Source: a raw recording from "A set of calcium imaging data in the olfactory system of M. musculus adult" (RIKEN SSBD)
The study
In vivo two-photon GCaMP imaging of the adult mouse olfactory system (sensory neuron cell bodies, their axon terminals in glomeruli, and mitral/tufted cells), comparing activity during different nasal airflows and during odors at several dilutions.

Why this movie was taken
It is one recording of many, not chosen for what it shows. It films mitral/tufted cells in the olfactory bulb (dendrites in glomeruli, inferred) with octylamine 1:100 and periodic airflow, one artificial sniff per 0.6 s (all inferred from labels, airflow also from signals). The series also has continuous-airflow trials. Odor onset is not recorded; about 54 s is inferred from sampled trials, and its end is unknown. GCaMP variant and mouse genotype are not given. Both panels show the same 509 x 24 µm strip (about 0.66 µm per displayed pixel). Top: gray fluorescence, fixed contrast. Bottom: dF/F against the mean of 47-52 s; black no change, red +30%, yellow +80%, white +150% or more, blue -25%, cyan -50%. 207 frames, 0.106 s apart, each the mean of 3 scans, cover 47.0-68.8 s of 76 s. About six frames span a sniff. Smoothing blurs fine detail; motion and bleaching are uncorrected.

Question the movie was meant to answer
Does the calcium signal change over time with periodic airflow and around the inferred odor time, and if so, where in the strip and with what timing?

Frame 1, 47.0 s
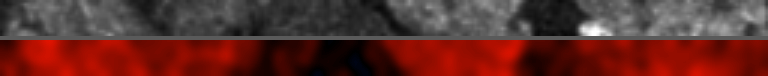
Mitral and tufted cells are the output neurons of the olfactory bulb, and each typically sends its apical dendrite into one glomerulus, where axons of sensory neurons sharing one odorant receptor converge. Those axons release glutamate; the dendrites depolarise and calcium enters, brightening GCaMP, while periglomerular and granule cells inhibit and shape the output. Some sensory neurons also respond to airflow itself, so known work holds that sniffing alone can pace this circuit [PMC7378796]. The experiment imposes a sniff every 0.6 s, then adds octylamine, testing whether odor changes the strength, place or timing of that rhythm.

The strip crosses several textured domains, probably dendritic tufts of neighbouring glomeruli, separated by dark gaps that may be vessels or unlabelled tissue. One small, very bright body beside a gap could be a juxtaglomerular tufted cell soma, but this is a guess. No odor is expected yet, but most bright domains already sit roughly 15–25% above their 47–52 s mean, while the dimmer central domain is near its mean. That unevenness suggests local calcium elevation, perhaps near the peak of an airflow-driven cycle in some glomeruli. A single frame cannot establish rhythm, and bleaching could raise an early frame slightly.

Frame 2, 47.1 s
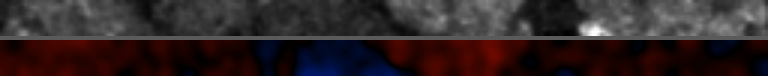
The mitral and tufted cell dendrites are losing calcium signal across nearly the whole strip: domains that were about 20% above their mean fall to only slightly above it within 0.1 s. That is far too fast for bleaching, which can be set aside as the cause of this change. It fits the falling phase of an airflow cycle: glutamate input from sensory axons wanes, local inhibition probably helps to end depolarisation, and pumps and exchangers clear calcium while GCaMP releases it.

The domains do not share one level. The central glomerular territory drops below its mean, so it is not simply silent as its near-mean level might have suggested; it may run ahead in the cycle. Its brighter neighbour stays the most elevated, perhaps because it peaks later or decays more slowly. The domain outlines hold their place, arguing against sideways movement, but a small focus shift could also dim everything together. A repeat every 0.6 s would be the test.

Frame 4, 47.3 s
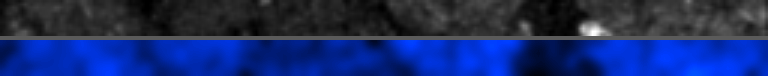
The mitral and tufted cell dendrites have nearly emptied the calcium of the last cycle, and the fall now spans every glomerular territory. Their signal drops below its mean by 47.2 s and reaches roughly 20–25% under it by 47.3 s, the second step smaller in places. Because that mean averages over whole cycles, this is probably the trough between sniffs rather than inhibition below rest; clearance outruns entry while sensory input pauses.

The territories swing by different amounts. The bright neighbour of the central domain goes from most elevated to among the lowest, so slow decay, suggested earlier, does not fit; it has a large, perhaps slightly later, cycle. The central domain fell first and now sits less far down, consistent with weaker drive or different timing. The very bright body and the adjacent dark gap barely change, which argues against dimmer illumination, though a small focus shift could still contribute.

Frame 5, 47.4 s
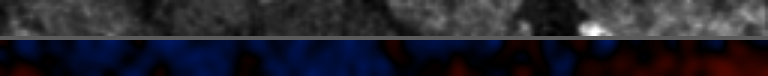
The mitral and tufted cell dendrites are refilling with calcium, so the trough lasted no longer than about 0.1 s and the next airflow cycle has probably begun. A fresh burst of glutamate from sensory axons would depolarise the tufts and let calcium enter faster than it is cleared. The signal recovers from roughly 20–25% below the mean to near it in most bright territories, all within one frame. This reversal about 0.4 s after the first high frame fits a 0.6 s cycle, though a full repeat is still needed.

The territory beyond the very bright body leads, already slightly above its mean toward the far end, and the bright neighbour of the central domain also climbs steeply. The central domain rises least and remains below its mean, so it probably does not run ahead in the cycle, as I suggested; weaker drive fits better. Outlines stay in place, but breathing-linked focus changes could still contribute.

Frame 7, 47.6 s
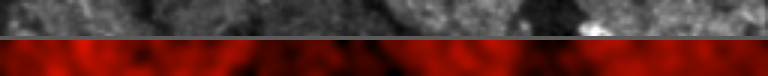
The mitral and tufted cell dendrites complete one full calcium cycle: most territories climb from near or below their mean to roughly 15–25% above it by 47.5 s and stay high at 47.6 s, 0.6 s after the first elevated frame. This return supports pacing by the imposed airflow before any expected odor, probably through sensory axons that respond to airflow itself. In trials of this series with continuous airflow the same tufts show no 0.6 s rhythm at this stage, which strengthens that reading. The steep rise, largely within 0.1 s, suggests a synchronous burst of glutamate release onto many tufts.

Timing differs only slightly between territories. The one beyond the very bright body, which led the rise, is strongest at 47.5 s and eases slightly by 47.6 s, as clearance or inhibition begins to catch up. The bright neighbour of the central domain and the dim territory on its other side hold their level, and the central domain fills late and least, to under 10%, fitting weaker or delayed drive. The unequal swings are harder to explain by a uniform focus shift, though one cycle cannot exclude tissue motion.

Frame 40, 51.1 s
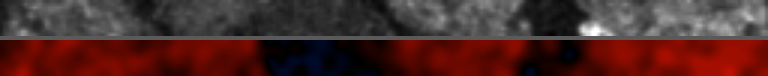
The airflow rhythm persists before the expected odor, and the central glomerular territory follows it weakly and irregularly. Most mitral and tufted cell dendrites are calcium-rich at 50.5–50.6 s, fall through their mean at 50.7 s to about 20–25% below by 50.9 s, and refill steeply by 51.1 s, in step with a 0.6 s sniff. In this sniff the central tuft peaks near 50.6–50.7 s at only about +12%, stays above its mean while its neighbours empty, and is slightly below it as they refill.

That offset belongs to this sniff rather than to a fixed delay: averaged over the sniffs since 47 s, the central rhythm is about a third the size of its neighbours' and in step with them to within a frame. It stops sharply at the borders of this roughly 90 µm territory, as expected if each glomerulus has its own input, which makes a uniform focus or illumination change a poor explanation. Weak airflow drive fits the small swing. Because the swing is small, spontaneous input or local inhibition could shift a single peak.

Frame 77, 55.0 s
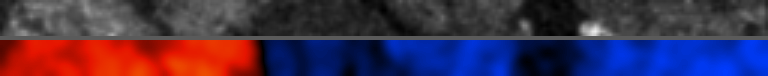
The mitral and tufted cell dendrites in the two adjacent territories on one side of the central glomerulus break from the shared rhythm, probably as octylamine begins to drive them. Up to 54.9 s they still cycle with their neighbours, emptying at 54.5 s, filling by 54.7–54.8 s and returning near their mean. Then, when another trough is due, they jump within 0.1 s to roughly 30–45% above it, exceeding the preceding airflow peak. Sensory axons carrying odor-responsive receptors probably release a new burst of glutamate here. The timing, about 1 s after the inferred onset, fits but does not prove odor arrival.

The other territories fall up to 20–25% below their mean, no deeper than at 54.5 s, so this looks like their ordinary trough rather than odor-evoked inhibition. The opposite signs and sharp border argue against a shared focus shift. The central tuft now swings weakly, almost in step, so its earlier delay was not fixed. Persistence over later sniffs would strengthen the odor reading.

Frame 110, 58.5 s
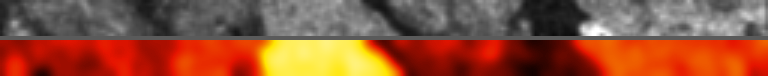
Octylamine has probably recruited most of the strip in sequence, the central glomerulus most strongly. The two first responders reached about +70–85% by 55.2 s. The central mitral and tufted cell dendrites leapt from about −8% at 55.0 s to +90% at 55.2 s and nearly +130% at 55.3 s. The territory beyond the very bright body rose beside them from −20% to about +75%. Staggered starts over 0.2–0.3 s suggest that odor-driven sensory input reaches threshold at different times in different glomeruli. The same tufts respond from about 55 s in continuous-airflow trials, so airflow pulses are not required.

By 58.5 s the central tuft stays roughly 65–120% above its mean through a sniff, probably because each sniff adds glutamate before calcium is cleared. It was weakly driven only by airflow. The first responders and the territory beyond the very bright body still ripple above their mean, but peak lower, at about +50–65%, consistent with adaptation or growing inhibition.

The glomerulus between the central tuft and the dark gap gave one larger peak, about +34% at 55.5 s, and then mostly swung about ±20%. Its timing has also split off: tufts that filled together before odor now peak in order, the first responders about 0.14 s before this one. Faster recruitment by odor or local inhibition could explain that lag.

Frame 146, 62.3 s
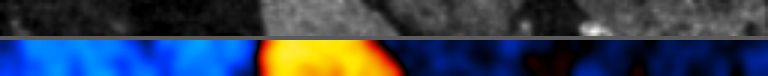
The odor response ends abruptly near 61.0 s, probably because octylamine has stopped, and the glomeruli diverge. The two first responders kept rippling above their mean until 60.9 s, then fell through it within about 0.2 s. Their mitral and tufted cell dendrites now lie about 20–40% below it with only a faint ripple, deeper than their airflow trough, so those troughs still held calcium from ongoing activity. In continuous-airflow trials the 0.6 s pulsing of the odor response stops at the same moment and these tufts sink likewise, which favours odor offset over slow adaptation. After-odor patterns opposite to the odor response are known in mouse bulb glomeruli [PMC13066794]. Local inhibition could cause the suppression, but reduced glutamate input often accompanies suppression of these cells [PMC8059884].

The central glomerulus climbed to about +140% near 60.2 s, stepped down at 61 s, and holds roughly +80–110%, so bleaching or a shared focus shift cannot explain the pattern. The territory beyond the very bright body drops to between −20% and +7%.

The glomerulus beside the dark gap instead surges to about +54% at 61.4 s, perhaps released from inhibition by its neighbours. It now peaks near 62.0 s, about 0.2 s before the territory beyond the very bright body, reversing their order during odor.

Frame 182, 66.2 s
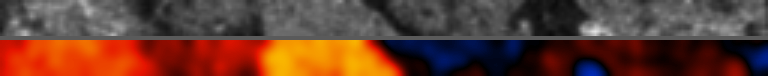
The two first responders have escaped their suppression, but not together. The outer one returned almost at once: its mitral and tufted cell dendrites were about 35% below their mean at 62.3 s and slightly above it at 62.5 s, while the one bordering the central tuft stayed 20–35% below through the next several sniffs and first peaked above its mean near 64.3 s. A sharp border between them suggests separate glomeruli released at different rates. By 66.2 s the outer one swings between roughly −5% and +40%, the inner between −15% and +20%. The recovery shows that the loss was reversible rather than bleaching, and the outer peak, above its pre-odor level, suggests rebound excitability.

The central glomerulus still holds a plateau, but it has sunk steadily to about +40–75%. If octylamine ended near 61 s, this activity outlasts its stimulus by seconds, as known for glutamate input to some glomeruli [PMC8059884]. The glomerulus beside the dark gap has fallen from a peak of about +34% to about ±15%, close to its airflow rhythm, while the territory beyond the very bright body has recovered to peaks of about +28%.

The outer tuft refills at 66.0 s, while the territories across the central tuft are still near their trough. The very bright body stays about 10–25% low, so inhibition, bleaching or a slight displacement is possible there.

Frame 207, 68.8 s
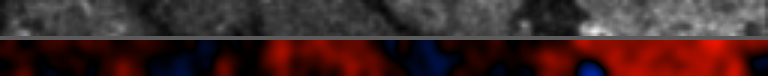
The central glomerulus has lost most of its plateau, and its mitral and tufted cells come close to emptying with each sniff. Its calcium peaks have dropped from about +73% at 66.1 s to +41% at 68.0 s and +24% at 68.7 s, with a trough near +6% at 68.4 s. Because octylamine probably ended near 61 s, this looks like the slow fading of an after-response: lingering glutamate input or prolonged excitability declines until clearance nearly catches up within a sniff.

The other territories keep cycling, so a shared loss of signal is unlikely. The one beyond the very bright body has regained a swing of about −15% to +30%, while the glomerulus beside the dark gap has sunk slightly, to about −20% to +10%. The first responders still lead by roughly 0.1 s: the outer one is already refilling at 68.4–68.5 s, when the territories across the central tuft are still low. Thus the outer tuft's near-mean level at 68.8 s is its falling phase, not lost activity. The outer peak remains about +40% and the inner has risen to nearly +30%, both above their pre-odor level, so the circuit has not fully reset, perhaps through lingering excitability.

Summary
Sensory axons drive mitral and tufted cell dendrites inside glomeruli, and local interneurons shape the response; GCaMP reports the resulting dendritic calcium. From 47.0 s, most territories filled and emptied together about every 0.6 s, swinging roughly ±20%, probably through airflow-sensitive input. The central glomerulus followed weakly and irregularly. At 55.0 s two adjacent territories jumped above their mean when a trough was due. The central glomerulus and the territory beyond the very bright body followed within 0.2–0.3 s, reaching nearly +130% and +75%. For six seconds these tufts rippled above their mean; the first responders' peaks sagged while the central plateau rose to about +140% near 60 s. Near 61.0 s the pattern switched within a sniff: the first responders fell to 20–40% below their mean, the territory beyond the bright body lost its elevation, and the glomerulus beside the dark gap surged to about +54%. The outer first responder escaped by 62.5 s, the inner about two seconds later. The central plateau stepped down at 61 s, then faded, cycling between about +6% and +24% by 68.4–68.7 s. Odor drive and inhibition probably shifted together, glomerulus by glomerulus.

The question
Yes for change, place and timing; largely for cause. The airflow rhythm is clear across most of the strip before 55 s and is absent at that stage in both continuous-airflow trials, so airflow pulses probably drive it; sideways motion is negligible. The odor response begins at 55.0 s in the two first responders, by 55.2 s in the central glomerulus and the territory beyond the bright body, and briefly at 55.5 s beside the dark gap, about 1 s after the inferred onset. A replicate with periodic airflow repeats this sequence almost frame for frame. In continuous-airflow trials, 0.6 s pulsing appears only from about 55 to 61 s, so octylamine probably reached the nose for about six seconds and the 61 s switch is its offset. Opposite signs at sharp glomerular borders exclude bleaching or a shared focus shift. Attribution to octylamine remains inference, because stimulus times are unrecorded and there is no blank trial.

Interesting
1. The first responders were excited during odor and suppressed as soon as it probably ended, while the glomerulus beside the dark gap rebounded and the central one stayed active. The sequence recurs in the replicate. Inverted after-odor patterns are known in mouse bulb [PMC13066794], but whether this reflects local inhibition or loss of sensory drive [PMC8059884] is open. Imaging glutamate or sensory terminals in the same glomeruli, or blocking GABA receptors locally, would separate these.

2. The central glomerulus followed airflow poorly but responded most to odor and outlasted it by seconds. Its ripple halved, from about 75 to 40 points, as the plateau grew, yet did not regrow as the plateau fell, so indicator saturation alone is a poor explanation. In continuous airflow the plateau ramps up slowly with almost no ripple, so airflow pulses may sharpen its onset and rhythm. Lower dilutions and slower sniffs would test this.

3. The order of filling changed. Before odor all the strongly cycling territories peaked within about 0.03 s; during odor the first responders led the glomerulus beside the dark gap by about 0.14 s, and after odor that glomerulus led the territory beyond the bright body by up to 0.2 s. Sniff phase may reflect the balance of drive and inhibition. The shift holds over many sniffs and in the replicate, but faster imaging is needed to measure it well.

